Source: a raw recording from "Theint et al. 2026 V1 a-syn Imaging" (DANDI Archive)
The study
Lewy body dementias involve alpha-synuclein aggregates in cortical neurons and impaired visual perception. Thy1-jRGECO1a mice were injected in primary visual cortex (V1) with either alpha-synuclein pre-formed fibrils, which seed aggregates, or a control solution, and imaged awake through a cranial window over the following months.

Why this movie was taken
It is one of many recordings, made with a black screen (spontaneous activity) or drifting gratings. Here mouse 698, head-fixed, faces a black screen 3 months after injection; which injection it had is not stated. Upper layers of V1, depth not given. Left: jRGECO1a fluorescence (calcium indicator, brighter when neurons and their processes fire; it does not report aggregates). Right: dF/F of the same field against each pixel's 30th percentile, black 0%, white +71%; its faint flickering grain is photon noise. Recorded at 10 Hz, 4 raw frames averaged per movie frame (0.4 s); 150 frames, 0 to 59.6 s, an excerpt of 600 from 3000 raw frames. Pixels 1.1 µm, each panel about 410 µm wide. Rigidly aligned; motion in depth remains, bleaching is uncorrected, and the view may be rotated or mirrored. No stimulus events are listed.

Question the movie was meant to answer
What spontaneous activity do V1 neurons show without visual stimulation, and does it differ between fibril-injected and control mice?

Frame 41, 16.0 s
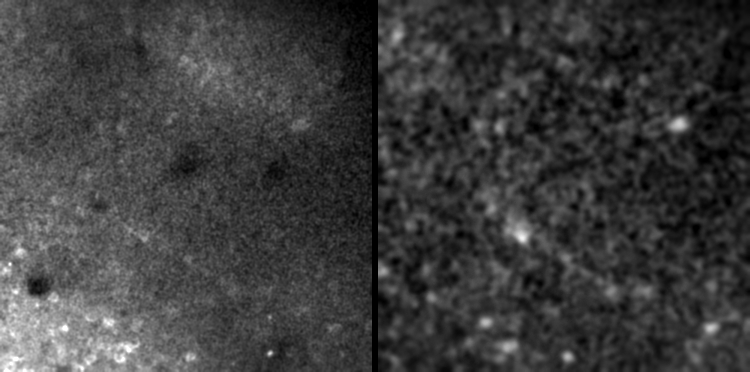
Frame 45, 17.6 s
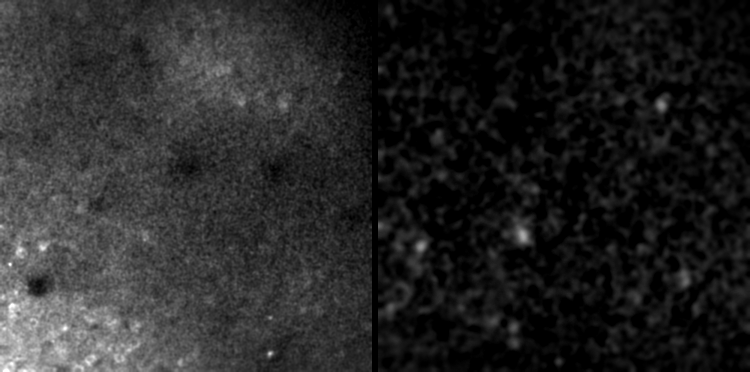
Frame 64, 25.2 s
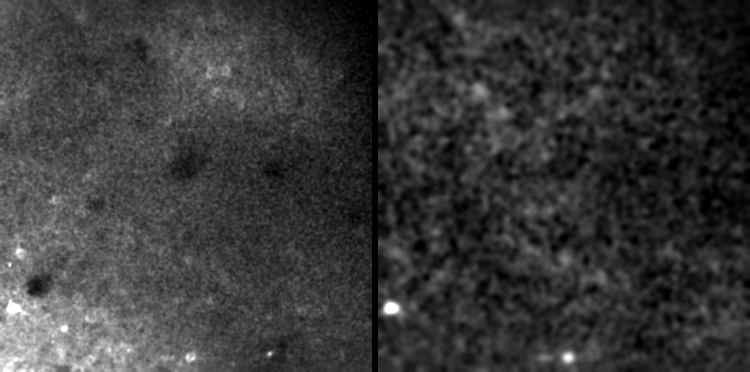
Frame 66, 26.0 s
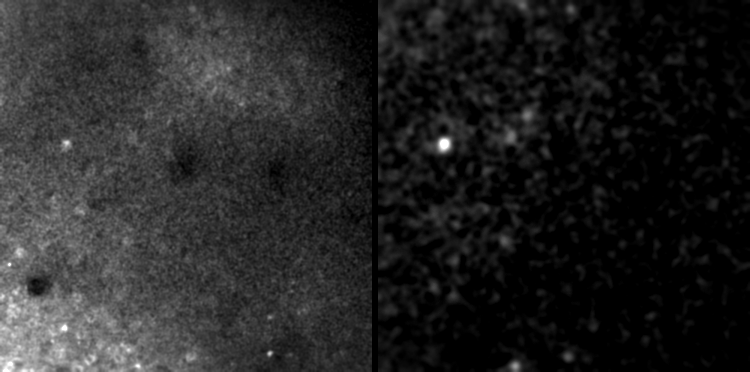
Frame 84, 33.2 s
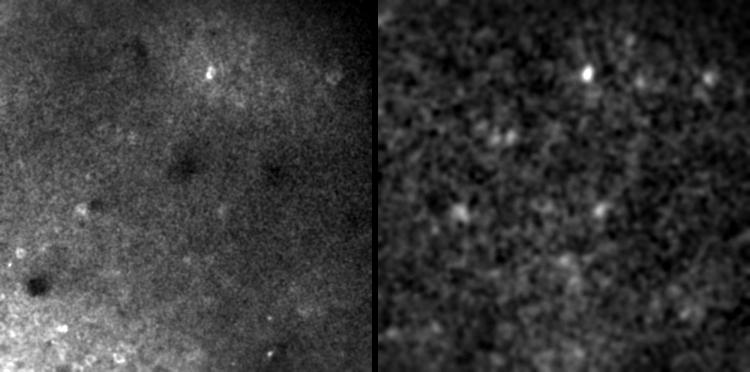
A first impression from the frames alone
One neuron's bursts sometimes include its processes and sometimes only its soma, apparently with network state. At 16.0 s this neuron shows a long straight process on both sides of the soma, and at 36.4 s short processes; surrounding neuropil is raised both times. At 18.4 s its soma is brighter and compact with no visible process, and at 40.8, 54.4 and 57.6 s it is again compact. Somatic signal size therefore does not predict whether processes are visible. Back-propagating spikes and local dendritic inputs both admit calcium to dendrites, so dendritic recruitment might depend on how much shared synaptic drive is present. A small depth change, or another neurite crossing the cell, could give the same appearance.

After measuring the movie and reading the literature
Faint line beside one neuron, no proven link
A faint line of calcium signal seen beside one mouse visual-cortex neuron during one of its bursts cannot be told apart from chance or a neighbouring fibre, and nothing ties it to that cell's firing or to the surrounding network.

The claim needs four things: a real process, belonging to this cell, seen in some bursts and not in others, and varying with network state. The first is doubtful, the second cannot be tested, and the last came out against it.

The soma is real, active in 23 of 150 frames in about eight episodes, and compact in its brightest frames, as the first reader saw.

The process is weak. At 16.0 s a faint line runs to the lower right for about 85 px. Picked by eye, it beats 99% of random lines in that frame, but a search of all directions around the soma over the four frames finds nothing beyond chance (p=0.41-0.64), and the line is broken near the soma. A left-hand line is absent at 16.0 s, clear in the next frame when the soma has nearly gone dark, and persists one frame more (p=0.008). That persistence is the best case for a real neurite.

Neither line goes with the soma: above 2 sd in 1 of 23 soma-on frames each, and in 4 and 5 of 127 soma-off frames. In 20 other soma-on frames the mean is zero, within limits of 16% and 6% of the original amplitude; a half-strength line would usually be missed in single frames.

Network state does not rescue it. Neuropil and its interaction with soma are not significant, and nine other high-neuropil soma-on frames show no line. Against this reading, frame 41 is at the 98th neuropil percentile, and in one other movie soma events with rays tended to higher neuropil (p=0.078). These are too weak to support a rule.

Processing could have produced the appearance. Averaging four raw frames hides sub-0.4 s order, so a soma pause and a focus jump look alike. Alignment was rigid, with no correction in depth. Contrast and smoothing turn grain into streaks; the measurements used the left panel, made linear, but it too is smoothed. The clip is 600 of 3000 raw frames, so other bursts are unseen. In frame 42 another cell dips with this soma, which fits focus change or a shared pause; landmarks and in-plane shift were steady and a focus score was not robust.

No clear repeat appeared in 0 of 3 other movies. The nearest paper opened, PMC6974354, already shows somatic events without dendritic signal in awake V1. The source paper could not be opened, and the injection is unknown. Nothing is left as new.

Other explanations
1. This cell's own dendrite, briefly active (about 15%). For: left line adjoins the soma and lies in its burst. Against: 1 of 23 soma-on frames; strongest when the soma is nearly off.
2. Focus change exposing a process (about 20%). For: in frame 42 the soma and one other active cell (111,323) dip and rebound together; that cell's is the only scored dip of 25 opportunities. A local-structure score was lowest of all frames at 42 (-2.5 sd). Against: that score is only -0.4 to -1.5 sd with other filters and masks; residual in-plane shift is at most 0.3 px in frames 36-50; landmarks steady; falls to 0.15-0.48 of peak in one frame are common, so a real shared pause fits equally. No z-stack exists, so it cannot be excluded.
3. Network-state dependent recruitment, the first reader's idea (about 3%). For: frame 41 is at the 98th neuropil percentile. Against: regression and 9 high-neuropil frames without a line, up to the 96th percentile; the left line peaks at the 70th.
4. Spike-rate dependent back-propagation (about 2%). Against: brighter frames 47 and 136 show no line.

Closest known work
PMC6974354 (passages opened), nearest: awake mouse V1 layer 5, GCaMP6s. Same: somatic events without a visible dendritic counterpart (about 40% attenuate toward the tuft, mainly small events). Different: identified cells, two planes, many events; here one unidentified cell, one plane, one burst. Nothing is left as new.
PMC7318612 (passages opened): z-motion changes small structures strongly and somata less; relevant to the focus rival; synaptic imaging, not dendrites.
PMC8643497 (passages opened): alpha-synuclein seeding and cortical imaging; passages found show no soma-process comparison.
PMC6664352 (abstract only): interpreting calcium by compartment is difficult.
PMC6181368 (abstract only): the Thy1-jRGECO1a mouse lines.

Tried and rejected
Residual PCA as a focus index: dominated by active cells, uninformative. Local focus score: initially suggestive, not robust. All-angle ray filter: does not flag frame 41 near the soma (max 1.7-2.0), though it flags 4.5 at 40-100 px to the lower right and 4.0 up-left in frame 42; it finds stronger rays elsewhere, 7.7 in frame 53, and 102 and 119 also reach 3.9 and 3.2. Generic soma-ray survey: neuropil rank 63.6 vs 64.2 (p=0.75) in the main movie, 76.8 vs 64.2 (p=0.078) in other2, 49.0 vs 57.6 (p=0.37) in other6, not computed in other3; soma size was larger with rays in the main movie (4.20 vs 3.01, p=0.002). My first draft read the lines as probably a real neurite; the look-elsewhere test lowered that.

